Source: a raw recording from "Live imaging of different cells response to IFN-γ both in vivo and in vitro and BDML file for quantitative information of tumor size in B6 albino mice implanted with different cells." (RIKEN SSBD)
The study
Tumour cell lines carry a two-promoter interferon sensing probe. GAS or ISRE response elements drive an mCherry-Akaluc fusion, and the constitutive PGK promoter drives nuclear Turquoise-GL as a reference. This movie uses the GAS version.

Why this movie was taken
It is one of the culture recordings from the untreated arm of a proliferation assay. Mouse BrafV600E melanoma cells grow in a glass-bottom 96-well plate with no IFN-γ added. Left: DIC. Right, same field: cyan is nuclear Turquoise-GL, red is GAS-driven mCherry-Akaluc, and overlap looks whitish. Widefield, 40x, one plane, field 327 µm wide. There are 11 frames over 20.6 h, about 2 h apart; time since plating is unknown. Single cells cannot always be followed between frames. DIC shading was removed and red lightly smoothed, with no registration, fluorescence background or bleaching correction. Red has few counts and is stretched far more than cyan, so visible red alone does not mean interferon stimulation. Brightness cannot be compared between movies.

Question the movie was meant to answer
Without added IFN-γ, how do cell number, cell arrangement and the two reporter signals behave over about 20 h?

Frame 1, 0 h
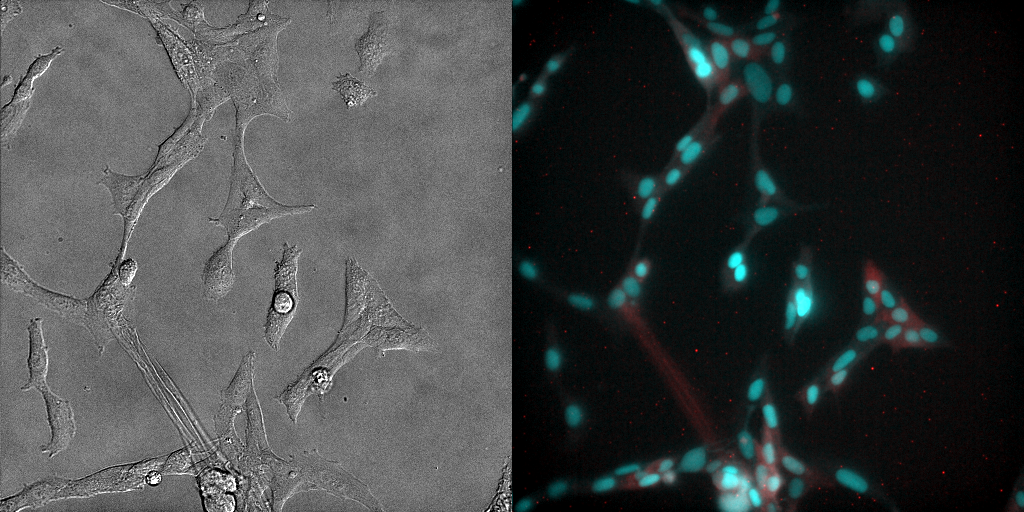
These mouse melanoma cells carry BRAF-V600E, which keeps MEK-ERK signalling on and favours division without much growth-factor input. Their probe adds two readouts. PGK drives Turquoise-GL constantly, marking every nucleus, whereas GAS elements drive mCherry-Akaluc when STAT dimers bind them. Normally IFN-γ acts through its receptor and JAK1/2 to phosphorylate STAT1, which dimerises and enters the nucleus. With no IFN-γ added, this recording tests how the cells grow and arrange themselves, and how far the reporter drifts by itself.

The culture starts sparse: several dozen nuclei sit in multicellular cords and islands, with a few small groups apart and much bare glass. Cells adhere to one another and probably pull on their contacts, since the cords have concave edges and a taut, fibrous bridge links two clusters. Proliferation is probably under way: one cell has rounded up with intense nuclear-marker signal, suggesting mitosis, although dying cells also round up. A close nuclear pair nearby may be recent daughters.

Reporter mCherry is weak and patchy, filling the cytoplasm of the triangular island, the bridge and parts of the larger clusters while other cells show little. This probably reflects basal promoter leak, integration differences or cell thickness, and is not evidence of interferon.

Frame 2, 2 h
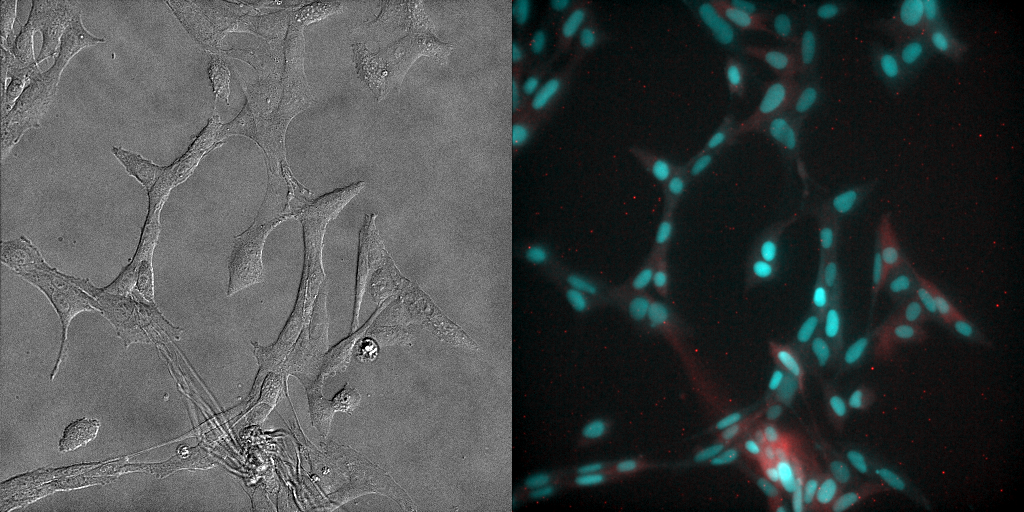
The cells are rewiring their network by migrating and making new contacts. A continuous cord now joins the central branch point to the lower cluster, across what was bare glass around the small island that held the rounded cell. That island probably merged with neighbours reaching in from either side, though individual cells cannot be tracked with certainty. Shifts of tens of micrometres in 2 h indicate motile cells, probably pulling themselves along by actin protrusion and actomyosin contraction.

The rounded cell is gone, and two bright nuclei lie close together in the new cord. This favours completed mitosis and respreading daughters over death. More nuclei are visible, but cells entering at the upper left contribute, so growth cannot be read from the count alone.

The fibrous bridge now looks looser and crumpled at its lower end, suggesting lost tension. mCherry brightened mainly in the heaped lower cluster. Thickness or autofluorescence from dying material could explain this, and there is no culture-wide GAS activation.

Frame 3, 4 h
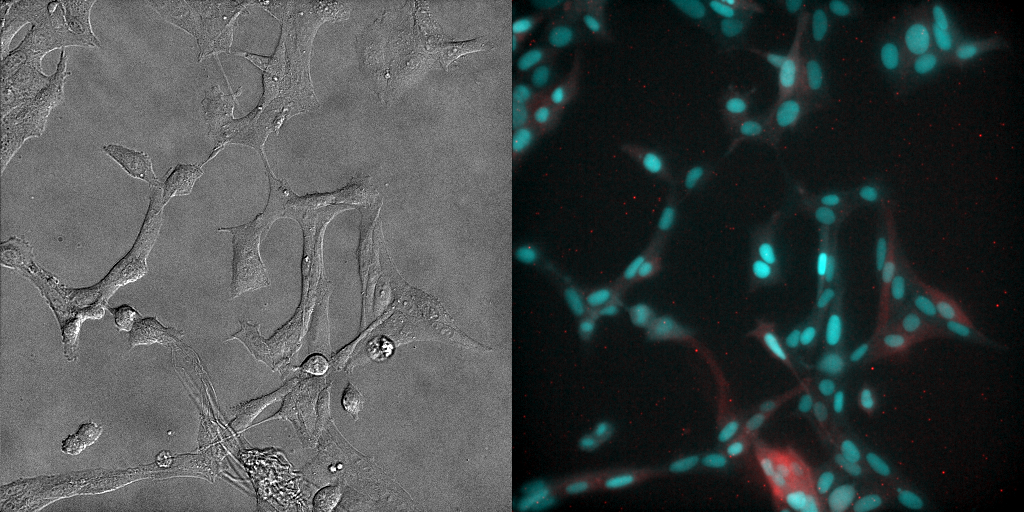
Proliferation is now clearer: a detached cell at the lower left, which had one nucleus, has become a pinched, two-lobed body with a smaller nucleus in each lobe. This fits late cytokinesis, and because the cell is isolated, neighbours moving in are unlikely. Another rounded cell near the lower junction has marker spread through its body, perhaps after nuclear-envelope breakdown, though defocus could look similar. The bright nuclear pair on the central branch still shares one apparent cell body, so it may be binucleate.

Cells keep remodelling the network. The central arm has met the tip of the triangular island, closing a loop. Meanwhile, the fibrous bridge has bowed and its upper-end cells have rounded and thinned their link to the left cord, probably through weakened adhesion and changing actomyosin tension. mCherry remains concentrated in the increasingly compact lower heap, favouring thickness or local autofluorescence over a shared GAS response.

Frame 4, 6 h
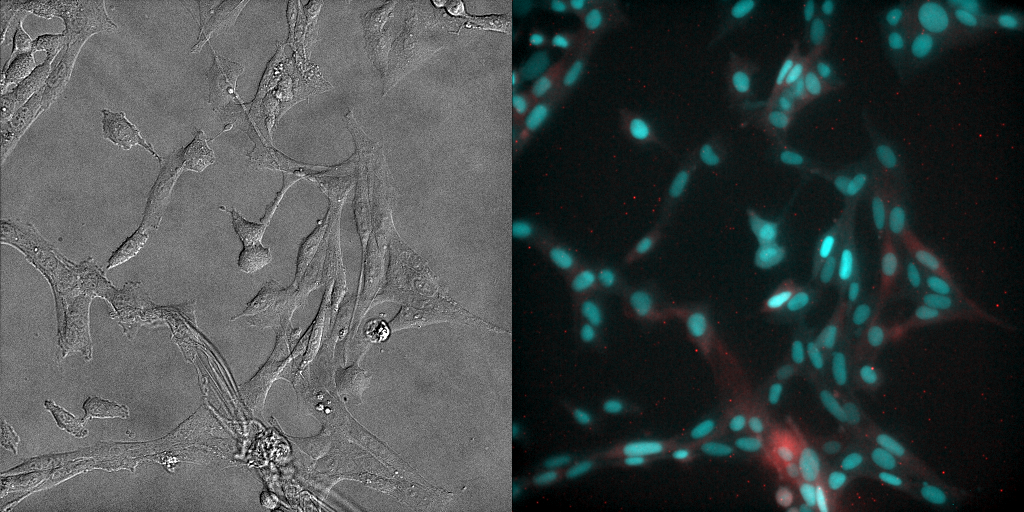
The detached cell at the lower left has completed division: its two lobes are now separate, respread daughters with one nucleus each, touching at most by a slender process. Near the lower junction, the rounded cell with diffuse marker is gone, which fits division, but its progeny cannot be identified.

I called the central nuclear pair possibly binucleate, but its body is now waisted, with one nucleus per lobe, favouring two cells or late cleavage. Turquoise-GL has also spread into their cytoplasm, perhaps from leaky or newly re-formed nuclear envelopes; injury is possible.

Cells are still redistributing tension. The left cord has lost its broad base at the lower-left junction, where its end cell now reaches by little more than a pointed tip, and a thread holds it above. In contrast, the rounded bridge cells have respread, so their adhesion loss was reversible, and the bridge is straight again. The right-hand loop has narrowed as elongated cells aligned into a bundle, probably by migration and contraction. mCherry remains local, without a shared GAS response.

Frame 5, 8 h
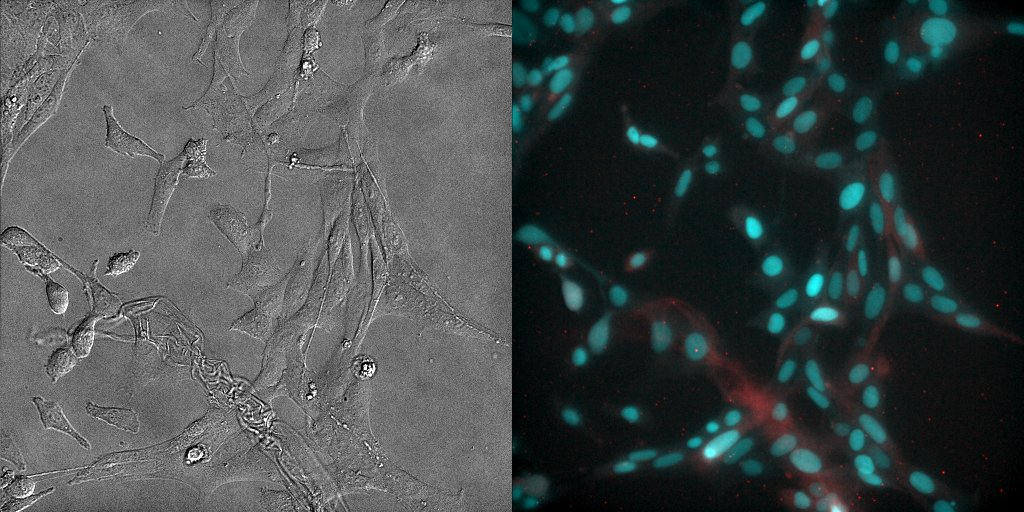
The left side of the network has lost its mechanical balance. The fibrous bridge to the lower heap has crumpled into folds, and several cells at its far end have rounded up, so anchorage there probably failed and stored tension recoiled. Two rounded cells carry marker through much of their bodies, which fits mitosis or simply rounding out of focus. The left cord has now come free of the junction: its end cell lies alone between the two, having lost contact with both. Meanwhile, the heaped upper cluster has spread into a flatter sheet, probably as adhesion to glass gained over cell-cell pulling.

Proliferation continues: the isolated upper-left cell and its cord neighbour, each with one nucleus at 6 h, now contain close pairs of nuclei. The neighbour's two nuclei cover about 45 µm² each, half the earlier 92 µm², and share its marker almost equally, as expected after mitosis. The central pair has become two spread cells with marker again confined to nuclei. This supports recent division with nuclear import restored, and makes the injury I suggested unlikely.

mCherry follows the bridge's folds rather than individual cells, favouring thickness or autofluorescent material over GAS induction.

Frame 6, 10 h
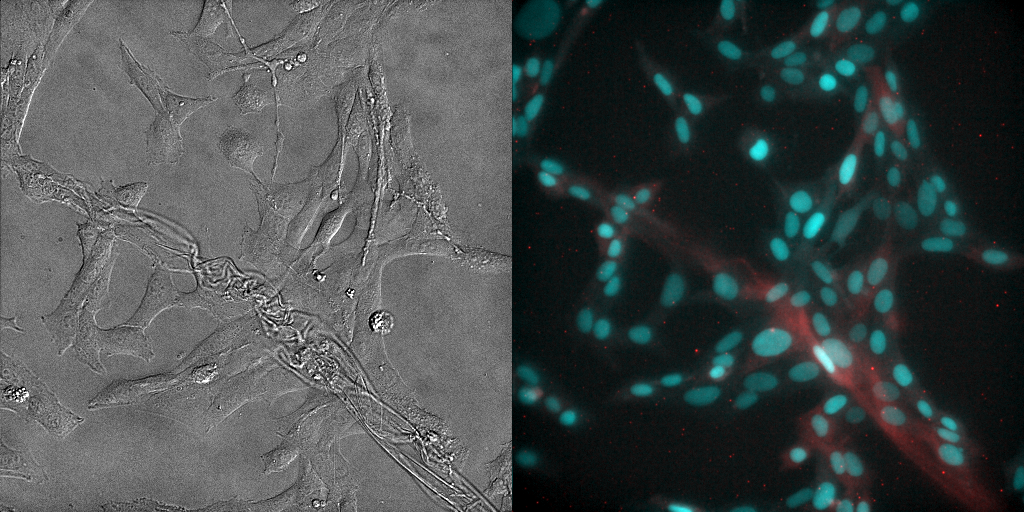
The bridge has regained an anchor. Cells that had rounded at its far end have flattened onto the glass as a branching group, and the thin arm reaching it from the left field edge has thickened into a cord running straight into the bridge. The end cell lost by the short left cord has joined here, but the rest of that cord stays apart with the upper-left cells. The bridge's anchorage failure was therefore reversible, probably through rebuilt focal adhesions and cell-cell contacts. Its middle stays crumpled, but fibres beyond it lie straight, so tension is only partly restored. Much of the field has shifted together by about 50 µm, probably stage drift, so I rely on changed contacts.

The two rounded cells with diffuse marker are gone and close pairs of small nuclei line the reattached group, which fits division. In the upper-left group, one nuclear pair has moved apart, supporting division there. The cord neighbour's pair has left the group. A small, dim nucleus in a crinkled cell nearby could be one daughter that migrated, but death or detachment is possible.

mCherry still follows the thick bridge and heap while spread cells stay dim, so there is no culture-wide GAS response.

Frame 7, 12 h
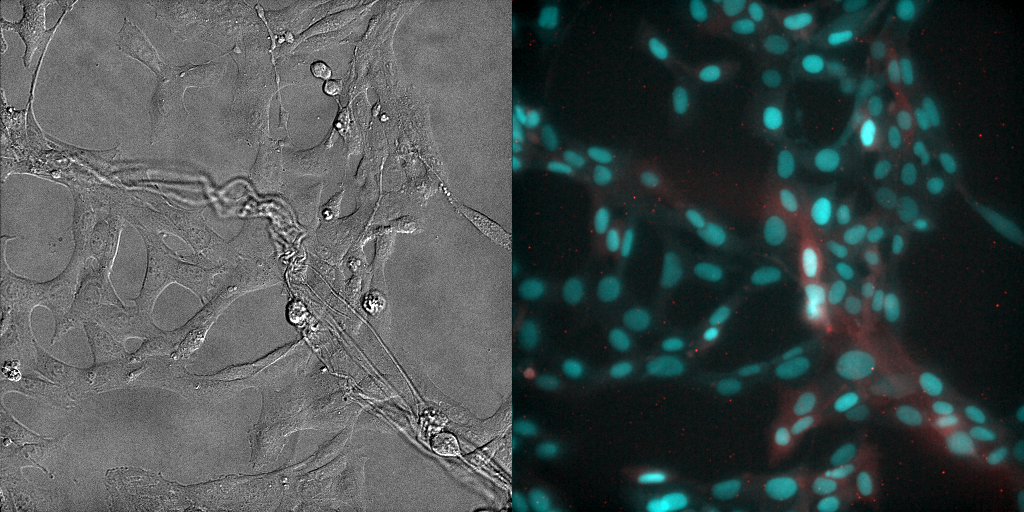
The cells have shifted from pulling on one long bridge to spreading between cords. The reattached left group has joined the lower-left cells into a mesh, its many contacts enclosing rounded windows of bare glass. Curved edges of this kind probably reflect contractile cells pulling between several anchors. More nuclei occupy this region, but migration and drift prevent attributing the increase to division alone. The three upper-left cells have moved apart but remain poorly connected.

The bridge has regained tension unevenly: its lower fibres are straight, while its crumpled upper bend is blurred, suggesting it lies above the glass. At the right, an elongated cell remains tethered by a thin, beaded process.

Along the bridge, a newly rounded cell has bright, two-lobed, partly diffuse Turquoise-GL, favouring mitosis, though death remains possible. mCherry is strongest here and along the adjacent bridge segment, no longer mainly along the folds. Cell rounding and thickness could raise both signals, and most spread cells still show no shared GAS response.

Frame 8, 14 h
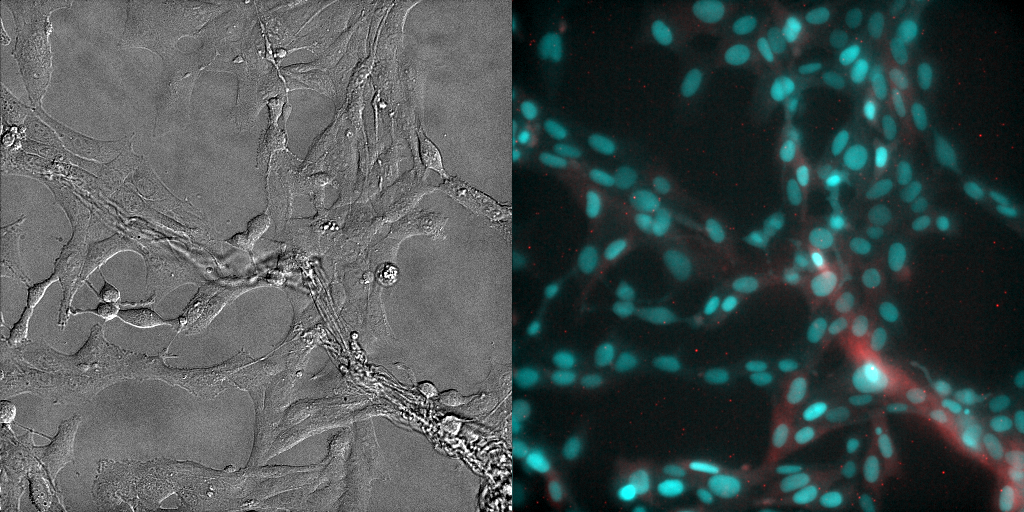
The network is tightening: slack bridge and broad mesh are both giving way to denser cords. The bridge's upper crumpled bend has been drawn out into straighter strands, while its lower half has thickened into a cell-rich rope, probably through actomyosin contraction and cells moving along it. On the left, part of the mesh has come apart. Cells there have narrowed or rounded and keep hold by thin processes, so pulling now seems to exceed adhesion locally. At the right, several nuclei line the former beaded tether, so cells probably entered along it and reinforced it into a cord.

A close pair of small nuclei at the mesh margin and two small rounded cells beside the bridge fit recent division. The fate of the two-lobed cell is unresolved.

mCherry is now strongest along the cell-packed lower rope but weak in the fibrous upper bridge. Stacked cells or locally higher basal expression explain this better than bridge fibres alone; spread cells still show no shared GAS response.

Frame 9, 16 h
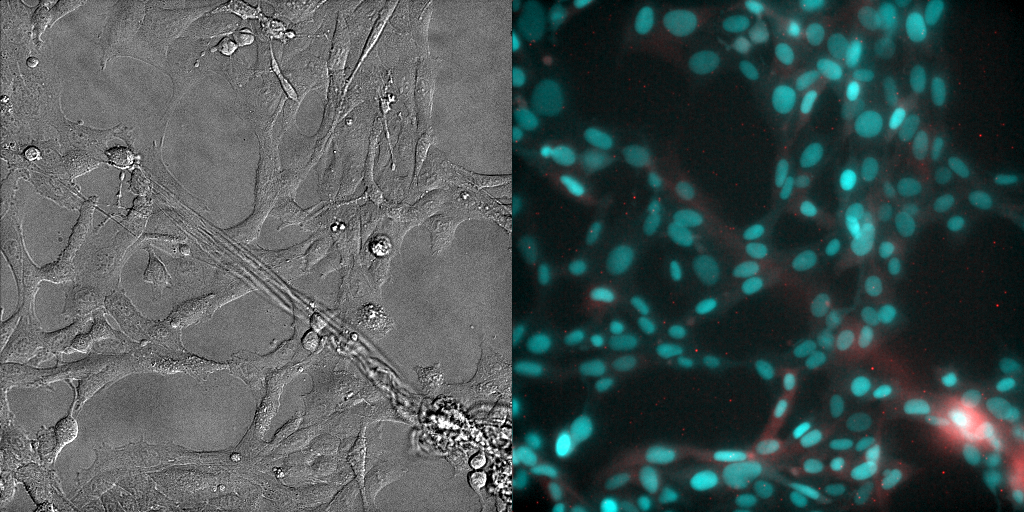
The bridge has come under strong, even tension. Its slack bend is gone, and a straight cable of parallel strands runs from a rounded anchor cell at the upper left to the lower heap. Nuclei are now sparse along the cable, while the heap is denser and more rounded. Cells that formed the rope at 14 h have probably been hauled or have migrated into the heap, driven by actomyosin contraction. The heap extends beyond the field and was only entering it at 14 h, so cells drawn in from outside may account for part of its size.

On the left, cells that had narrowed or rounded have flattened and reconnected into a broad mesh, so their loss of adhesion was local and reversible. At the top, a newly rounded clump with faint, diffuse marker may be detaching or dividing.

Several close nuclear pairs along the cords fit continuing division, though crowding could also bring neighbours together.

Bright mCherry is now confined largely to the heap while the taut strands are dim. The heap's mCherry also exceeds that of the sheet relative to Turquoise-GL, so stacking alone, which should raise both, may not explain it. Local basal expression or autofluorescence could add to it; spread cells show no shared GAS response.

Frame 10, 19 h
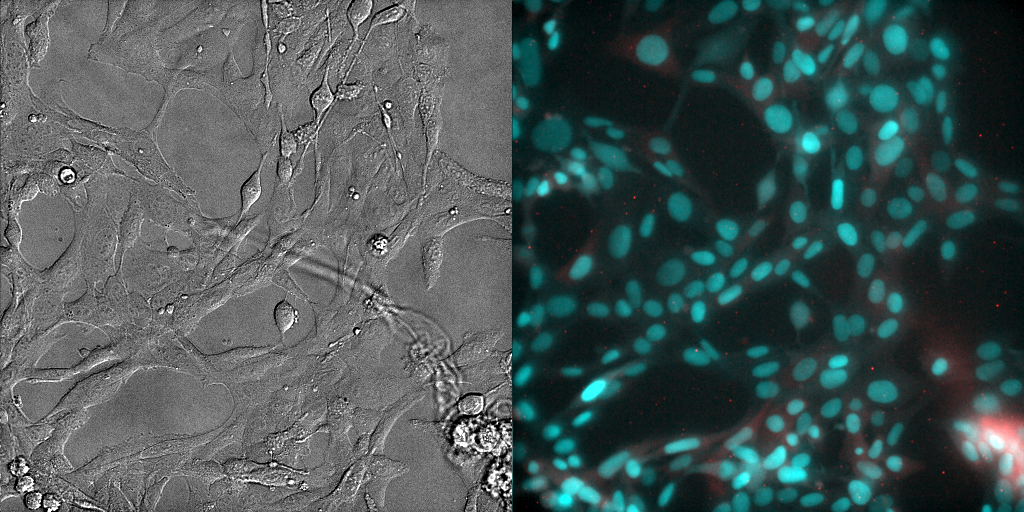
The cable has given way after its tight phase. Its rounded upper-left anchor cell is no longer at that end, and the parallel strands have become a shorter, blurred band that folds near the heap. Contractile pull probably overcame adhesion there, so the cable recoiled and lifted off the glass, although tearing within it is possible.

The attached network did not collapse with it. Cells have spread into broader sheets and cords around rounded windows, so their own contacts to glass and neighbours now carry most of the load. Nuclei are more numerous, and small ones crowd the lower cords, which fits continuing division plus migration. Several rounded or spindle-shaped cells, held by thin processes, carry diffuse Turquoise-GL. Mitotic envelope breakdown could explain this, but a leaky nucleus or defocus could too.

mCherry stays brightest in the heap, with a faint haze along the recoiled band. Spread cells remain dim, so denser growth has not brought a shared GAS response.

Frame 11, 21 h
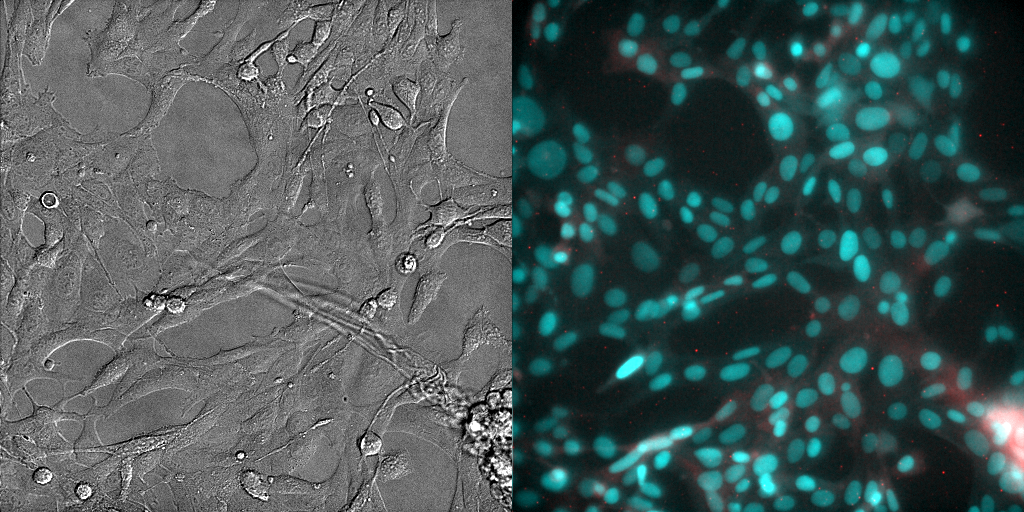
The cable has come back under tension. The blurred, folded band now runs as straight parallel strands from the heap to the middle cord, where narrow nuclei line up closely along the cord. The strands have probably re-anchored there and passed load to those cells, so the failure at 19 h was reversible and did not completely sever the cable.

Elsewhere, cells have spread into a more continuous sheet. The lower-left window has narrowed, but the large upper one persists. Two spindle-shaped or rounded cells with diffuse marker have gone, which fits division or respreading, though their fates were not captured. Other rounded cells remain.

Over 21 h, several dozen nuclei have become a far denser population. Division contributed, but migration prevents a growth rate from the count. One elongated cell keeps exceptionally bright Turquoise-GL, probably stable high expression. mCherry stays strongest in the heap, with weak signal along some cords. Without IFN-γ, the cells proliferated and remodelled with no shared GAS response.

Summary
BRAF-V600E sustains MEK-ERK growth signalling in these cells. PGK marks nuclei with Turquoise-GL, while STAT dimers on GAS elements would raise mCherry. At 0 h, sparse cords and islands held about 70 nuclei. An isolated cell divided between 2 and 6 h, and close nuclear pairs later suggested further divisions. Cells kept making and losing contacts: a new cord joined clusters at 2 h, a loop closed at 4 h, and a left cord thinned to a tip at 6 h and came free by 8 h. By 10 h only its end cell had joined the bridge. From 12 h, cells spread into meshes, which became broad sheets with rounded gaps by 19-21 h. A fibrous cable repeatedly slackened and tightened: it was crumpled at 8-10 h, straight at 16 h, folded at 19 h and straight again at 21 h. Actomyosin pull against changing adhesion probably drove this. mCherry stayed patchy and became strongest in heaped cells at the cable's end, a heap that entered from the field edge from 14 h.

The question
The movie answers this partly. Nuclei in the field rose about threefold, from about 70 to about 225 (0 versus 21 h), and the isolated division at 4-6 h confirms proliferation. Two other untreated recordings rose 3.5- to 4.6-fold. Arrangement is clear: sparse cords became a mesh, then a nearly continuous sheet with gaps (0, 12, 16 and 21 h). Turquoise-GL stayed nuclear in most cells and its brightness per nucleus barely changed, so its total rose with nuclear number, about 3.3-fold. mCherry was strong locally in the heap, but the typical level around nuclei stayed flat, with no culture-wide GAS response. Migration, field drift and loss of cells prevent a growth rate. Without a treated control or background correction, weak reporter activation cannot be excluded.

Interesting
1. The cable has few nuclei along much of its length, yet folds and retightens. It could be cell-deposited matrix pulled by cells, or long cell processes. I am confident in the slack-taut cycles, unsure of composition. Stain fibronectin, collagen and F-actin, then cut the cable by laser or inhibit myosin II.

2. A few nuclei are much larger than their neighbours, including at the upper left at 16-21 h; the largest cover about 300 µm², against a median near 95 µm². This could mean polyploidy after failed division, or flattening. The size difference is clear, its cause unknown. Measure DNA content and nuclear volume, count centrosomes, and image every few minutes.

3. The heap's mCherry is strong while crowded cells in the sheet stay dim, so density alone is a poor explanation. Part of its rise comes from the heap entering the field. Thickness contributes: in another untreated recording, a bright heap dimmed in both reporters as it flattened. Here, however, the heap's mCherry is also high relative to Turquoise-GL, so autofluorescent dying cells, high basal expression or local STAT signalling may add to it. I favour thickness plus one of the first two, with low confidence. Compare reporter-free cells, take z-stacks, stain for death and phospho-STAT1, and add a JAK inhibitor.

